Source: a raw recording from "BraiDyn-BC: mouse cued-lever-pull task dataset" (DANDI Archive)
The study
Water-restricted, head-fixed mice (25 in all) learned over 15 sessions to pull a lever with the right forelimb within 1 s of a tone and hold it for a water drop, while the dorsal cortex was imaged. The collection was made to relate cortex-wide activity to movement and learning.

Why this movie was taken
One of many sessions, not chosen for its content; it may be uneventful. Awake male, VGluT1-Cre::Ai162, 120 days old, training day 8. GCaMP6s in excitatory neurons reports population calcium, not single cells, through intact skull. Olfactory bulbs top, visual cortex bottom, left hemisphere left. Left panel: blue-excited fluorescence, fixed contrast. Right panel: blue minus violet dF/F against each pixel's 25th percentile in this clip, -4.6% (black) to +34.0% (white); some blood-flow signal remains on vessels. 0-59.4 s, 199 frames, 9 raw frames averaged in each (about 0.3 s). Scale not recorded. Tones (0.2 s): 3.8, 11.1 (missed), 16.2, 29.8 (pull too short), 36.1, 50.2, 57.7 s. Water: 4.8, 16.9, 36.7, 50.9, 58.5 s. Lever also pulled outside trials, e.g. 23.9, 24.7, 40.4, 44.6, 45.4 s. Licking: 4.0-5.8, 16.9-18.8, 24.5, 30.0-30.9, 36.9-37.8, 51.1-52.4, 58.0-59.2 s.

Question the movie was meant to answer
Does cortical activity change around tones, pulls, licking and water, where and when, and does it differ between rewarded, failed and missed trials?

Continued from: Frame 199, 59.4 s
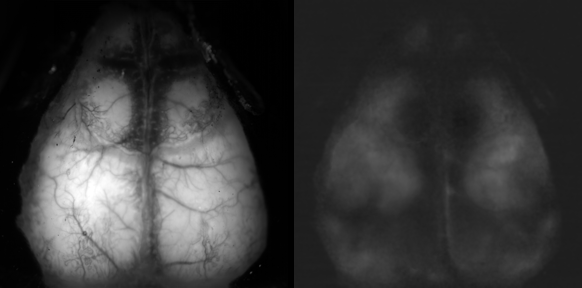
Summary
Excitatory neurons across the dorsal cortex fire in linked groups, and VGluT1-driven GCaMP6s reports their summed calcium. Two states recurred. In the first, visual, retrosplenial and frontal cortex burst together while limb and trunk cortex stayed low (1.8, 3.0, 11.1, 12.9, 14.1, 22.2, 28.8 and 48.9 s; 27.3 s with little frontal activity). No logged pull or lick started these bursts, and nearly all fell where the load sensor showed a still body. Anterolateral frontal cortex often peaked one frame after visual cortex, and bursts often ended within a frame or two, leaving limb cortex deeply low (11.7, 13.5, 49.8 s).

In the second, bilateral limb and trunk cortex became active around pulls and licking, often with anterolateral frontal and lateral somatosensory cortex, probably mouth and forelimb fields (4.2-6.0, 16.5-18, 30.6-31.8, 36.6, 50.7, 58.2-59.4 s). It often outlasted licking, then faded over seconds. It also accompanied unrewarded pulls (24.3-25.2, 44.4-45.0 s), and a weaker limb pattern appeared with no task event logged (0.0, 15.9 s). Across 2 s bins limb activity followed the load sensor closely (rank correlation about 0.85), while visual cortex ran opposite (about -0.4 to -0.5). Movement and posture therefore explain the limb pattern better than water. A third pattern, paired medial frontal and far-lateral foci in a still body (43.2, 57.3 s), was probably whisking.

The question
Partly. Cortical activity changes clearly around pulls and licking: limb, then often lateral somatosensory and anterolateral frontal cortex, is active in all five rewarded trials. In each, limb cortex began rising within about half a second of the tone and before the water, and in the first also before the logged pull (4.2 s), so reward did not start it. The failed trial rose at a similar delay and later peaked as high as the 36.9 s trial, so outcome did not separate them. The missed trial lacked this pattern (11.4-12.9 s). No separable tone or water response appeared. Pre-tone states did not predict outcome. Most of the signal was bilateral, but a probable forelimb field rose more on the left around 10 of 11 pull onsets and not in bursts, which fits the right forelimb; command and feedback could not be separated. Pull, licking and posture overlap, and one missed and one failed trial cannot establish outcome differences or learning effects.

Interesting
1. Limb cortex drops below reference while visual and frontal cortex bursts or fades (11.7, 22.8, 49.8 s). Networks alternate with stillness and movement, as the load sensor confirms at 2 s resolution, perhaps through inhibition or shared thalamic drive. The alternation is fairly certain; the mechanism is not, and blood signal may deepen the lows. Body video, pupil tracking and thalamic silencing with electrode recordings would test it.

2. Visual cortex peaked one frame before anterolateral frontal cortex in five of nine bursts (1.5, 3.0, 22.2, 28.8, 48.9 s) but not at 11.1, 12.9, 14.1 or 27.3 s. This could be corticocortical spread or staggered thalamic or arousal drive. Confidence is low to moderate, limited by 0.3 s sampling and slow GCaMP6s. Lag analysis of raw frames and brief visual cortex silencing would help.

3. Medial frontal and far-lateral foci (57.3 s) give way to limb and mouth fields during licking (58.2-59.4 s), perhaps a switch from whisking to reward-directed movement. A similar handover precedes the pull at 44.6 s. The whisking identity is a guess from position; barrel cortex does project to whisker motor cortex (PMC5938399). Whisker video and area mapping across many trials would test it.

